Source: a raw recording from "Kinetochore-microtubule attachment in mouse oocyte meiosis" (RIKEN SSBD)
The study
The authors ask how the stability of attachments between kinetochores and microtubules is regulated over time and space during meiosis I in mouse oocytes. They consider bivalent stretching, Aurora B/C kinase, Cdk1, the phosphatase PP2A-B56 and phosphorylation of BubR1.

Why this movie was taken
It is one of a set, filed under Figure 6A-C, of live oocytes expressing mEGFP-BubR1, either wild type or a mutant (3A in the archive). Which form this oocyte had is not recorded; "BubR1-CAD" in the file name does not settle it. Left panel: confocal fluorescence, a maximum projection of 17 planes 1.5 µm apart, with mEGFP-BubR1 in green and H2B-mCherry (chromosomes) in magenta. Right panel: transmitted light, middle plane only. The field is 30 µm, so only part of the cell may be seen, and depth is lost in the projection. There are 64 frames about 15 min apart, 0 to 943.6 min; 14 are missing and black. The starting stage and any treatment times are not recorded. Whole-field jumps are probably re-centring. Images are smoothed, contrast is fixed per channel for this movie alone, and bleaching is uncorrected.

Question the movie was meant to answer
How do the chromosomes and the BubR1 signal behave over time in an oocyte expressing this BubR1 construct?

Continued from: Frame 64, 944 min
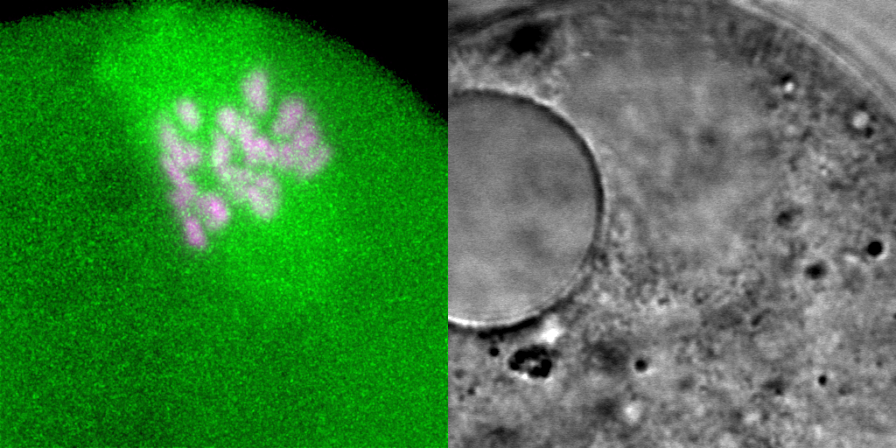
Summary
This mouse oocyte resumed meiosis, separated homologues and entered a probable metaphase II arrest. Its germinal vesicle broke down between 15 and 30 min, presumably through Cdk1 activation. mEGFP-BubR1 gathered at the nuclear edge by 15 min and formed kinetochore foci by 60 min. Bivalents surrounded a central, probably microtubule-filled zone by 90 min. Some were stretched between two foci by 135–150 min, consistent with opposing pulls on homologues held by chiasmata.

Alignment lagged: bivalents gathered briefly at 255 min, strayed along the spindle again until about 315 min, then formed a loose plate that tilted and tightened by 464–479 min. BubR1 foci weakened as attachments presumably matured. Homologues separated by 494 min, about 7.5–8 h after envelope breakdown, probably through APC/C activation and separase cleavage of arm cohesin.

The retained chromosomes scattered by 584 min without a visible nucleus re-forming, regained BubR1 foci, and largely aligned by 644 min. They stayed condensed in one array through 944 min without visible sister separation. Separate chromatin about 15 µm away (569–689 min) was probably the partner set, but polar-body extrusion was not confirmed.

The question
The movie answers the descriptive question partly. BubR1 foci appeared on prometaphase I bivalents (60–150 min) and stayed strong on stretched ones to 225 min. A drop at 285 min was partly shared by the diffuse signal, but foci then lost about a third of their strength by 404 min while the diffuse signal held steady, so loss from kinetochores is likely. They remained small at plate edges (449–479 min) and were undetectable at anaphase (494 min). They returned in prometaphase II (584–599 min), then became sparse. Chromosomes bioriented, aligned slowly and separated homologues (150, 419, 494 min), so this construct permitted anaphase I.

Outcomes differ across the set: of three other oocytes examined, one also separated homologues, while two stayed in meiosis I with prominent foci to the end. Without their constructs this cannot be assigned to wild type or 3A. Tilt, depth and missing frames limit the measurement of BubR1 loss, and the movie cannot show PP2A-B56 recruitment or measure attachment stability; paired oocytes of known construct are needed.

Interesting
1. Biorientation preceded stable alignment by hours in meiosis I, with apparent reversals at 255–300 min, whereas most chromosomes aligned within about an hour in meiosis II. Meiosis I attachments may turn over more, or its spindle may become bipolar more slowly. I am fairly confident of the difference in this oocyte, not of its cause. Tubulin imaging, kinetochore tracking and cold-stability assays across oocytes would test it.

2. Diffuse BubR1 was enriched in the spindle region (150, 584, 944 min). It could bind spindle components, or simply have more accessible volume where organelles are excluded. The enrichment is clear, its cause uncertain. Co-imaging inert mCherry, nocodazole treatment and FRAP would separate these.

3. An organelle-free sphere about 15–16 µm across lay beside the meiosis II spindle. A similar refractile body sat near the nucleus at 0 min, and such bodies are also present early in the other three oocytes, so it is probably an oil droplet left by microinjection rather than a polar body or vacuole. Confidence is fairly high that it is not a polar body, moderate that it is oil. Comparing uninjected oocytes, with a lipid dye and full-depth imaging, would test its identity and any effect on spindle position.

